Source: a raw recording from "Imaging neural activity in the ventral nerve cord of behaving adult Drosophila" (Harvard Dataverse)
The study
The authors open the dorsal thorax of adult flies to image nerve cord neurons by two-photon microscopy while the tethered fly moves its legs on an air-supported ball. MDNs are descending neurons; in earlier work, artificially activating them made flies walk backwards, but their natural activity was unknown.

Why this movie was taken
It is one whole trial of many, collected to assess MDN functional properties. Left: x-z cross-section of the neck connective; GCaMP6s (cyan, calcium), tdTomato (red, activity-independent), white both. Spots are not individually identified and may include other axons; left/right is unrecorded. 0.145 µm/px horizontally, depth scale unknown. Right: infrared side view, yellow tint marking movement, black where video is missing (it covers 1.0-289.5 s). 300 frames, 0.968 s apart, each the mean of 2 scans, smoothed, not motion-corrected. Air puffs at 135.9, 176.5, 192.0 and 250.9 s; behaviour is otherwise spontaneous. Steps and walking direction are not resolved. No control group. The trial may be uneventful.

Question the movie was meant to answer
Does the calcium signal in these axons change during the trial, and is any change related to the fly's movements or the puffs?

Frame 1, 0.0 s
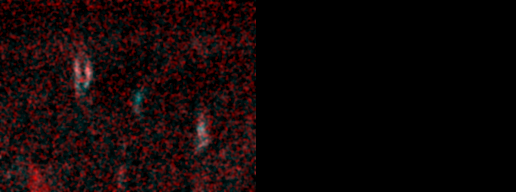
Moonwalker descending neurons carry commands from the brain to the leg circuits of the nerve cord, and here their axons are cut in cross-section as they pass through the neck connective. From other work, there are two such cells per brain hemisphere, and driving them artificially makes flies walk backwards. Spikes running down an axon open voltage-gated calcium channels, and GCaMP6s brightens as calcium binds. It decays over a second or more, so it reports bouts of firing rather than single spikes. tdTomato ignores calcium, so a real response should raise GCaMP against a steady tdTomato signal, whereas movement of the tissue should shift or dim both. The trial asks whether natural activity follows spontaneous movement or air puffs.

At the start, the labelled axons show no clear sign of strong activity, though one frame cannot set a baseline. Two outer profiles carry both markers; one is split by a dim core, perhaps two neighbouring axons or one axon with a dye-poor centre. A smaller profile between them is mostly GCaMP, which could mean higher calcium or simply little tdTomato. Deeper patches hold mainly tdTomato and may not be these axons. The fly's behaviour is not yet recorded.

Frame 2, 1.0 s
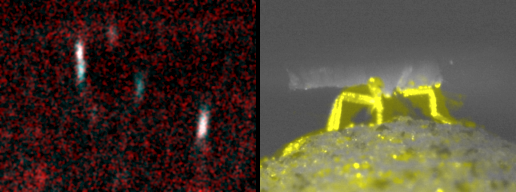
The fly is moving as its behaviour comes into view: movement marks its legs and patches of the ball, so the limbs are probably pushing the ball around, though neither stepping nor direction can be read. This first view cannot show when the movement began.

The descending axons may be starting a calcium rise, but it is not yet secure. Both outer profiles are sharper and brighter. In one, GCaMP6s gains clearly more than tdTomato, as spiking would cause; in the other, the two markers rise nearly together and every profile has shifted a little, as they would if the connective had moved, or moved less during the scans. Leg and body movements could tug on the neck this way. The middle, mostly GCaMP profile is also a little clearer, and a faint new patch nearby carrying both markers probably drifted into the plane.

The split outer profile is now a single narrow one, so the dim core was probably one structure caught at two positions in the averaged scans.

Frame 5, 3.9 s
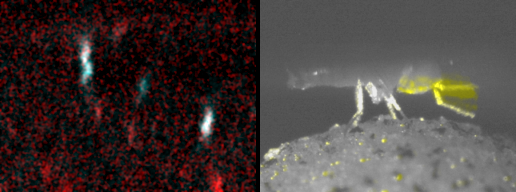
Both outer descending axons show a shared calcium rise as the fly stops moving the ball, so these neurons probably fired a bout of spikes around the end of that movement. At 1.9 s several legs sweep, the ball's surface streaks, and GCaMP6s has already gained on tdTomato in both. The ratio peaks at 2.9 s, about double its starting value, while tdTomato stays roughly level and the middle profile does not follow, so a shift of the tissue does not explain it. The outer profiles look wide or doubled at 1.9 s and compact again once the ball stops, which fits body movement shifting the connective between the averaged scans.

By 2.9 s the ball is nearly still and the remaining legs stand planted, while the limbs at one end, probably the forelegs, reach out into the air and stay in motion through 3.9 s. This could be rubbing, as in grooming, though contact between the legs cannot be resolved. GCaMP is already weakening at 3.9 s, so the brightness during foreleg movement is probably calcium left from firing that began while the legs were sweeping. No puff has been given.

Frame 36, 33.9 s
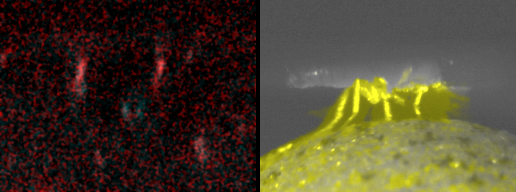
The fly alternates between pushing the ball with sweeping legs and holding the ball nearly still while its forelegs work in the air, and within one of the movement bouts both outer axons fire again. The earlier rise has largely cleared by 5.8 s, and GCaMP6s then sinks slowly to a low level by about 15.5 s. The legs resume sweeping at 18.4 s with calcium still low. Between 21.3 and 22.3 s, about four seconds into this movement, GCaMP roughly doubles relative to tdTomato in both axons; it peaks at 23.2 s and is low again by 28 s. The middle profile does not follow. No puff has been given.

The rise starts with the legs and ball moving. The forelegs are in the air at 24.2 s while GCaMP is still high, but similar foreleg movement from 28 to 32 s comes with low GCaMP, so the brightness at 24.2 s is probably carry-over.

By 33.9 s, during vigorous movement of most legs, the axons are dim, the middle profile looks hollow or doubled, and a tdTomato-rich profile has appeared above it. The connective has probably moved a different section into view, so this low GCaMP cannot be read as silenced firing.

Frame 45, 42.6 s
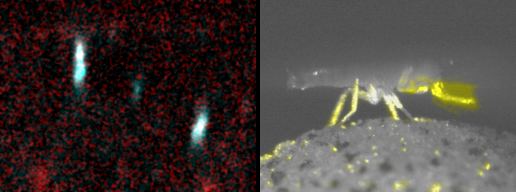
Both outer axons now show their largest calcium rise so far, so these descending neurons probably fired a long bout of spikes. They are dim and mostly tdTomato at 34.9 s, brighten in both markers by 36.8 s, then become GCaMP-dominated from 37.8 to 41.6 s, with a ratio about four times its value at 35.8 s. Better alignment with the imaging plane could explain some of the brightening, but not this shift in ratio. The axons rise together, which suggests shared input or direct coupling: a preprint reports that gap junctions synchronise the four MDNs (PMC13001486). The middle profile stays dim, so the change is not a general rise in GCaMP signal.

No puff has been given. The legs have been sweeping since about 33 s, yet GCaMP is low at 34.9 and 35.8 s and rises only at 36.8 s, so leg movement alone does not predict it. A particular manoeuvre, possibly backward stepping, could, but direction is unreadable. By 42.6 s the ball is nearly still and the forelegs work in the air, while the axons remain bright, so calcium outlasts the movement. Doubling of one axon at 40.7 s shows the connective is still moving.

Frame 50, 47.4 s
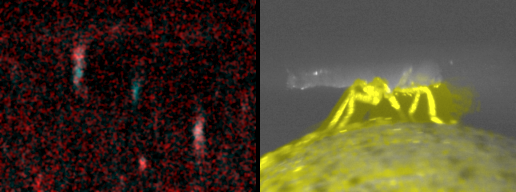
The calcium rise in both outer axons ends, so the bout of firing inferred earlier has probably stopped and calcium is being pumped out. The decline begins during the pause: by 43.6 s GCaMP6s has already lost about a third of its strength in both axons, though they are still bright, while the fly holds the ball nearly still and works its forelegs in the air. By 44.5 s the legs are sweeping again and the fall continues, leaving tdTomato increasingly dominant through 47.4 s.

Tissue motion contributes: tdTomato dims too, one axon doubles at 44.5 s, and a deep tdTomato profile comes and goes. It does not easily explain the shared fall in ratio, because the middle profile keeps its GCaMP.

Vigorous leg movement and a fast-turning ball at 47.4 s accompany low calcium, which strengthens the view that these axons do not simply report leg movement. Because the fall starts before the legs move again, and GCaMP6s lags spikes, firing probably ended by about the time the fly stopped.

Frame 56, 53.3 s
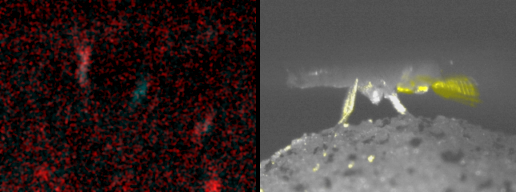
The two outer descending axons stay at low calcium after their earlier bout, with no new sign of firing as the fly winds down from moving the ball to holding it still. GCaMP6s stays weak relative to tdTomato in both through 53.3 s. The legs sweep intermittently while the ball slows, the forelegs briefly come down onto it near 50.3 s, and by 51.3 s they are back in the air. At 53.3 s the other visible legs are planted and only the forelegs move vigorously, probably grooming.

Similar foreleg movement over a still ball came with bright GCaMP at 42.6–43.6 s, so neither this behaviour nor stopping reliably accompanies the calcium signal. Residual calcium from earlier firing could explain that brightness.

At 53.3 s both outer axons dim in both markers and all three profiles slant or blur, so the connective probably shifted during the scans even with most legs still. Foreleg, head or gut movements could pull on it.

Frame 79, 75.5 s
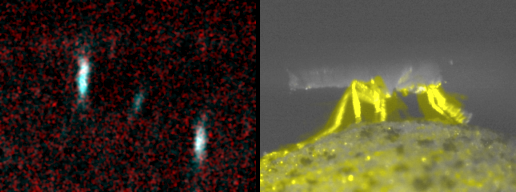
Both outer descending axons show two more strong calcium rises, so they probably fired at least two more bouts of spikes. They stay tdTomato-rich through 63.9 s, at first while the legs sweep and the ball moves. At 64.9 s GCaMP6s is clearly up in both, as the ball slows with the forelegs down and a hind leg swings back. It dominates from 65.8 to 67.8 s and falls to near half its peak ratio by 70.7 s; a small shared bump follows at 71.6-72.6 s. GCaMP is low again at 74.5 s and high at 75.5 s. The pair changes together while the middle profile does not follow, which again fits shared brain input or coupling. Better alignment may add brightness, but it would not alone raise GCaMP relative to tdTomato.

No puff has occurred. The forelegs are up over a nearly still ball at 67.8 s, but by then the rise is already three seconds old; the second rise starts with most legs moving and the ball turning fast. Foreleg activity therefore follows the firing rather than starting it. Equally vigorous leg movement from 58 to 62 s came with low calcium, so general leg movement does not account for it either. A particular manoeuvre could, but walking direction remains unreadable.

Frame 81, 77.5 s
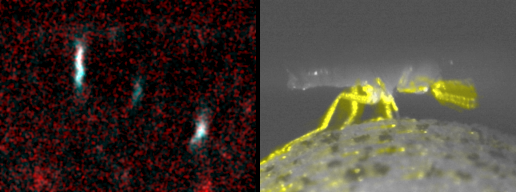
The two outer descending axons still hold raised calcium as the fly changes from pushing the ball to working its forelegs in the air. At 75.5 s most legs move and the forelegs reach down to the ball; by 76.5 s the forelegs are lifting, and by 77.5 s they beat in front of the head while the ball slows but still drifts.

GCaMP6s stays strong in both axons at 76.5 s, then looks slightly whiter at 77.5 s, so calcium may be starting to clear. The connective is also shifting, however: one axon becomes short and slanted, and deep tdTomato patches appear, so this small ratio change is not secure.

Because the rise was present before the forelegs lifted, foreleg movement probably did not trigger it. The same order occurred at 40.7–42.6 s, supporting carry-over from firing during the preceding movement or its ending. Yet the stop near 53 s came with low calcium, so stopping alone is not enough.

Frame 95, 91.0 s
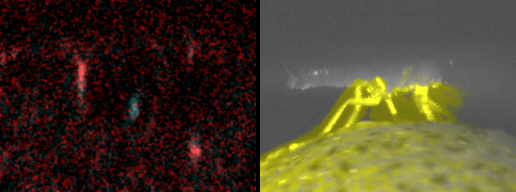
The two outer descending axons return to low calcium, so their bout of firing has probably ended and calcium is being pumped out. GCaMP6s has already dropped in both by 79.4 s, amid vigorous leg and ball movement, then fades until tdTomato dominates at 86.2–89.1 s. The small loss I called insecure at 77.5 s was therefore probably the start of this decline.

Much of the fade occurs while the supporting legs are planted and the ball is nearly still. The axons blur at 84.2 s, but they are compact again with clear tdTomato at 89.1 s, and the middle profile keeps its GCaMP, so drift out of the plane does not explain the loss. The slow tail could be lingering calcium or sparse late spikes.

The forelegs keep working throughout this pause, so their movement does not sustain MDN firing; carry-over better explains the earlier brightness. At 91.0 s vigorous leg and ball movement has resumed with GCaMP still low, though GCaMP6s lag could hide spikes that have only just begun.

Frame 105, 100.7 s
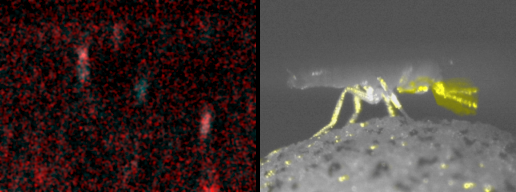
The two outer descending axons go through a bout of walking-like movement and a full stop without a clear burst of firing. The legs keep sweeping, with the ball slowing near 92.9–93.9 s and turning faster again at 95.9–97.8 s. By 100.7 s the other visible legs are planted, the ball is almost still, and the forelegs beat in the air ahead of the head.

GCaMP6s becomes slightly stronger relative to tdTomato in both axons around 92.9–95.9 s, then partly fades, never approaching the earlier GCaMP-dominated peaks. A few spikes could explain this, but so could motion: at 93.9 s all three profiles double together, the sign of a connective that shifted between the averaged scans.

Ten seconds without a strong rise makes a GCaMP6s lag an unlikely explanation for the low signal when movement resumed at 91.0 s. Like the stop near 53 s, this one shows that neither leg movement nor the switch to foreleg activity is enough to recruit these neurons strongly.

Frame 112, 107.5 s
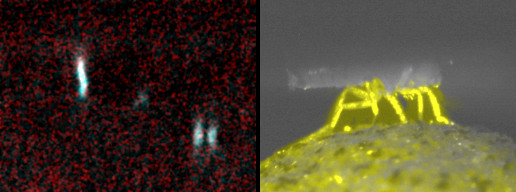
The two outer descending axons begin another strong calcium rise, probably another bout of spikes, and here the order against behaviour is clear. The legs start sweeping by 101.7 s and the ball moves through 105.5 s, yet both axons stay dim or tdTomato-rich until about 104.6 s. GCaMP6s begins to gain on tdTomato at 105.5 s, while the ball is still turning, is further up in both at 106.5 s, when the ball has briefly slowed, and dominates at 107.5 s as vigorous movement resumes.

Firing therefore probably began about four seconds into the movement, too late to be explained by GCaMP6s lag from its onset. The brief slowing at 106.5 s comes after the rise has started, so it is unlikely to be the trigger and could instead be a consequence. A change within the bout, such as a turn or reversal, could recruit these neurons, but direction is unreadable and no puff has been given.

At 107.5 s one axon appears twice because the connective shifted between scans, yet both copies are GCaMP-rich while the middle profile stays dim, so motion alone does not explain the rise.

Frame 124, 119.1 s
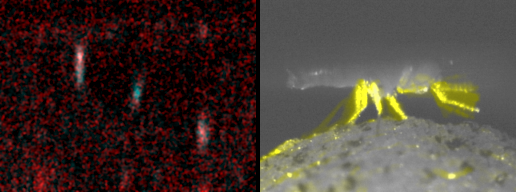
The two outer descending axons finish this bout of calcium activity, so firing probably stopped around 109-111 s and calcium is being cleared. GCaMP6s dominates both from 108.4 to 110.4 s, while the legs still sweep and the ball slows. At 111.3 s, with the supporting legs planted and the forelegs in the air, both axons have dimmed but are still GCaMP-rich; the ratio then falls quickly and tdTomato prevails by 113.3-115.2 s. This decline over a few seconds into a standstill fits GCaMP6s outlasting spikes, and supports treating the brightness seen in earlier pauses as carry-over.

The middle profile keeps its GCaMP and is clearer at 119.1 s, so a general loss of GCaMP signal cannot explain the fall.

Vigorous leg and ball movement at 117.2 s brings no strong rise, even by 119.1 s, when the ball has nearly stopped, the forelegs beat in the air and the rear legs still move. These neurons therefore seem to be recruited in only some movement bouts; what distinguishes those bouts remains unreadable.

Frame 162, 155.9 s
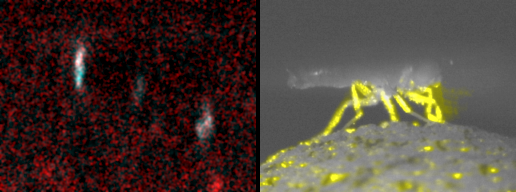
The two outer descending axons show a strong, abrupt calcium rise at the first air puff, so the fly's MDNs probably fired in response to it or to the movement it set off. GCaMP6s is low in both from 123.9 to 133.6 s, including a spontaneous start of leg movement at 127.8 s that brings no rise. By 134.6 s the forelegs are down and the fly is almost motionless. In the frame labelled 135.5 s, which spans about the time of the puff, the legs and ball start to move and GCaMP begins to climb; at 136.5 s it is about three times its earlier ratio in both axons, while the middle profile does not rise. It fades over about six seconds and is low by 143.3 s, as the fly goes back to working its forelegs. Imaging at one frame per second cannot say whether spikes or leg movement came first.

A second rise comes without a puff. GCaMP creeps up as the legs and ball move from 147 to 151 s, rises steeply at 152-153 s as movement briefly eases, and peaks at 153.9 s, 18 s after the puff. By 155.9 s it is already weakening in both axons. A puff is therefore not needed to recruit these neurons.

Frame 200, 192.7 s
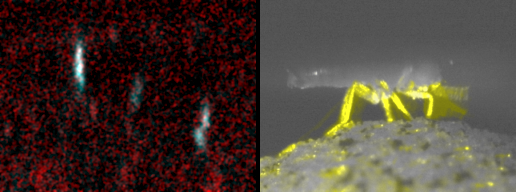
The two outer descending axons respond to the second and third puffs with the same abrupt rise as to the first. GCaMP6s is low through vigorous leg and ball movement at 168.5 s, foreleg work over planted legs, and near-quiet legs at 175.2 s. In the 176.2 s frame, which spans about the time of the second puff, the fly starts moving and GCaMP climbs; at 177.1 s it is about three times its earlier ratio in both axons. It then stays raised, with several smaller peaks, until about 188 s while the legs mostly keep moving. GCaMP6s decays faster than that elsewhere in this trial, so firing probably continued or repeated after the puff.

The signal falls during a standstill with the forelegs beating and reaches about half its level by 190.7-191.7 s. By 192.7 s, 0.7 s after the third puff, it has more than doubled again in both axons, with the legs moving. This is a fresh rise, not a remnant of the previous one. One axon's doubling is tissue motion, but the middle profile does not brighten with the pair.

Three puffs out of three are now followed by a rise within about a second, whereas spontaneous starts from a standstill, as at 57.1, 90.0 and 127.8 s, brought none within two seconds. Sensory recruitment by the puff, or by the startle it evokes, is now likely.

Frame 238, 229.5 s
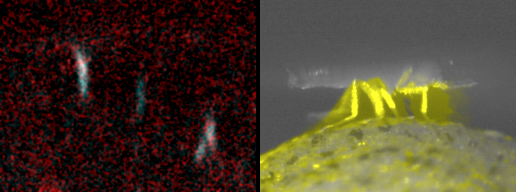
The two outer descending axons let the third puff's calcium rise decay, stay mostly quiet through a long stretch of vigorous movement, then fire a strong bout with no puff behind it. The puff response is brief: GCaMP6s is still high at 193.6 s, much weaker by 194.6 s, and tdTomato dominates by 198.5 s while the forelegs beat over planted legs.

From about 200 to 221 s the legs sweep and the ball turns fast almost without pause, yet GCaMP stays low apart from small shared bumps near 212 and 219 s. This is the trial's clearest sign that sustained leg movement does not by itself recruit these neurons. Between 220.7 and 222.7 s GCaMP then doubles in both axons while the middle profile does not follow, and it stays near its peak through 224.6 s, with the ball slowing only at the end. Better alignment may add brightness, but it would not raise the ratio.

This rise, about 30 s after a puff, shows that touch is not necessary; it does not weaken the evidence that puffs can be sufficient. By 229.5 s GCaMP has partly fallen although the legs still sweep, so calcium can decline without a standstill.

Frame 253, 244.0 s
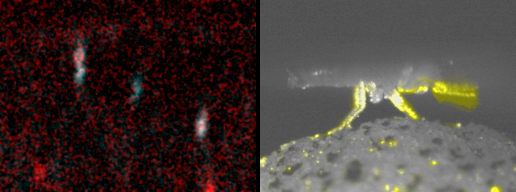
The two outer descending axons probably fire another unprompted bout, about 40 s after the last puff, before the fly settles. GCaMP6s turns upward in both at 230.4 s, as the ball slows with the forelegs down, peaks at 233.3 s, remains high through 236.2 s, then weakens until tdTomato prevails at 239.2-242.1 s. The middle profile stays dim during the peak, so better alignment alone is a poor explanation.

At 230.4-232.4 s the ball has slowed and several legs are bent or held out in distinct postures, though still moving. The rise at 64.9 s also began during a slowing, so a pause or change of manoeuvre may accompany recruitment; this is a guess, since direction is unreadable, other rises began with the ball turning fast, and slowing elsewhere came with low calcium.

The fast ball at 236.2 s comes with calcium still high and about to fall; the doubled axons there reflect tissue motion. As movement ends at 243.0 s, GCaMP steps up a little in both axons and is still partly raised at 244.0 s, when the supporting legs are planted and the forelegs beat in the air. This small change could be a few spikes at the stop, well below a full bout.

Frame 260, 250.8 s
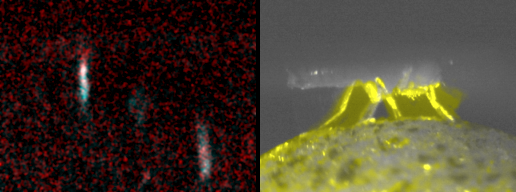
The fly comes to rest and then abruptly bursts into movement around the last puff, and both outer descending axons start a calcium rise in the same frame. The forelegs beat until about 245.9 s. By 247.9 s they are lowered and almost quiet, and through 249.8 s the ball and other visible legs are still. GCaMP6s settles to a steady, moderate level relative to tdTomato in both axons, somewhat above the lowest values of earlier pauses, so MDN firing is probably sparse or absent during this rest.

At 250.8 s the legs and ball move vigorously. The label falls 0.1 s before the puff, but the frame spans about a second, so it probably includes the puff and the start of the fly's response; a startle cannot be separated from a spontaneous start by this timing alone. GCaMP rises by more than half in both axons, more than tdTomato does, and the ratio is up by about half. One axon stretches and the middle profile blurs, so tissue motion is also present, but it would not make both axons gain GCaMP over tdTomato. The timing matches the first three puffs.

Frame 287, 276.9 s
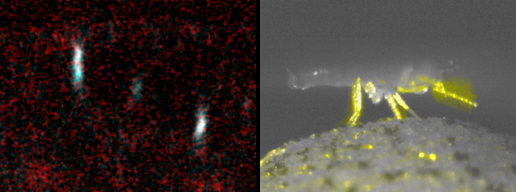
The two outer descending axons complete a clear calcium rise after the last puff, then stay low through continued movement until they fire one more unprompted bout. GCaMP6s peaks in both at 251.7 s, about 0.8 s after the puff, at roughly twice its ratio during the preceding rest, while the middle profile does not follow. It is weaker by 253.6 s, modest at 255.6 s and low by 256.5 s, although the legs and ball keep moving vigorously. All four puffs in this trial have now been followed by a rise within about a second.

tdTomato then prevails through 273.0 s despite almost continuous leg movement, which again separates movement from firing. At 273.9 s GCaMP starts up in both axons, and at 274.9-275.9 s it is about twice as strong relative to tdTomato as before, with the legs and ball moving vigorously. The bout therefore begins during movement, before the fly stops.

By 276.9 s the supporting legs are planted, the ball is nearly still and the forelegs beat in the air, while both axons are compact and still bright in both markers. The brightness in this pause is probably calcium left from the preceding firing.

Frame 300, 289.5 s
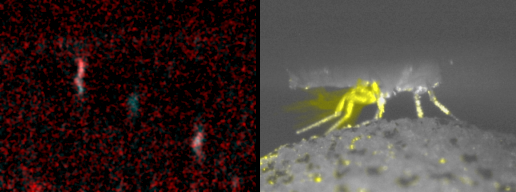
Calcium clears from the two outer descending axons while the fly stays almost in place, so their last bout of firing had probably ended by about 277 s. GCaMP6s has weakened in both by 278.8 s, and tdTomato prevails from 280.8 s, although the forelegs keep beating over planted legs until then. The middle profile keeps its GCaMP, so tissue motion does not explain the fall. This supports reading the 276.9 s brightness as carry-over from earlier firing.

The fly then changes its behaviour: the forelegs come down by 282.7 s, and by 285.6 s the hind legs stretch back beside the abdomen and work in the air over a still ball. This is probably hind-leg or abdominal grooming, though rubbing contact cannot be resolved. The hind legs touch down at 287.6 s as the ball briefly moves, then keep moving at 289.5 s over a nearly still ball. GCaMP stays low throughout, so this vigorous hind-leg movement does not strongly recruit these neurons either.

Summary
Moonwalker descending neurons carry brain commands to the leg circuits, and spikes let calcium into their axons, raising GCaMP6s against calcium-insensitive tdTomato. Two outer profiles, probably MDN axons, showed repeated shared calcium rises from a low, tdTomato-dominated state, peaking near 2.9, 23.2, 40.7, 66.8, 76.5, 109, 136.5, 153.9, 180 (raised from 177 to 188), 192.7, 223, 233.3, 251.7 and 275 s. Each rise, two to four times the preceding ratio, probably reflects a bout of spikes, with calcium then cleared over a few seconds. The middle profile did not follow them. Tissue motion often shifted or doubled all three profiles, but does not easily explain these shared ratio changes.

The fly alternated between moving the ball and holding it nearly still with its forelegs in the air, and worked its hind legs near the end. The strong rises began while legs were moving, none while the fly only worked its forelegs over a still ball; calcium often stayed high into the following pause, as at 42.6 and 276.9 s.

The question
The movie answers much of it. Calcium clearly changes: compare 47.4, 100.7 and 289.5 s (low) with 40.7 and 109 s (high). Movement is related but insufficient: calcium stayed low through vigorous movement from about 200 to 217 s, and the rises near 22, 37 and 105.5 s began about four seconds into movement. Whether backward walking distinguishes the active bouts cannot be read. Forelegs working in the air do not sustain the signal (82-89 s).

All four puffs were followed by a rise within about a second (136.5, 177.1, 192.7 and 251.7 s), more than expected from puff times shifted at random within the trial. Spontaneous starts from a standstill at 57.1, 90.0 and 127.8 s brought none within two seconds. In another trial of the same fly, recorded minutes earlier, GCaMP rose after 20 of 23 puffs, mostly with the ball already turning. Puffs therefore probably recruit these neurons, but about ten of the rises had no puff, so puffs are not required. Whether the puff acts directly or through the startle it evokes stays open, because leg movement began in the same frame.

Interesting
The two outer axons rise and fall together (correlation of GCaMP about 0.96). They may share brain input or be coupled: a preprint reports that gap junctions synchronise the four MDNs (PMC13001486). I am confident of the co-variation on this timescale, not its cause. Recording with the gap junctions removed could test it.

Some rises begin as the ball slows (64.9, 230.4 s), but others begin with it turning fast. In a trial from another fly, the largest rise began as the fly stopped and calcium stayed high through much of a standstill of about 20 s, so walking is not needed to keep it high. MDNs might be recruited by a halt, turn or reversal; this is a guess. Ball tracking and leg-pose estimation, aligned to the calcium ratio after allowing for GCaMP6s lag, could test it across trials.

The middle profile remains GCaMP-rich but tdTomato-poor, without following the outer pair (100.7, 192.7 s). A similar GCaMP-rich profile lies between the main ones in trials from two other flies, so it is probably a consistent axon outside the outer pair rather than an accident of expression in this animal. Tracing it to its cell body, or imaging with a cleaner split-GAL4 line, would help.

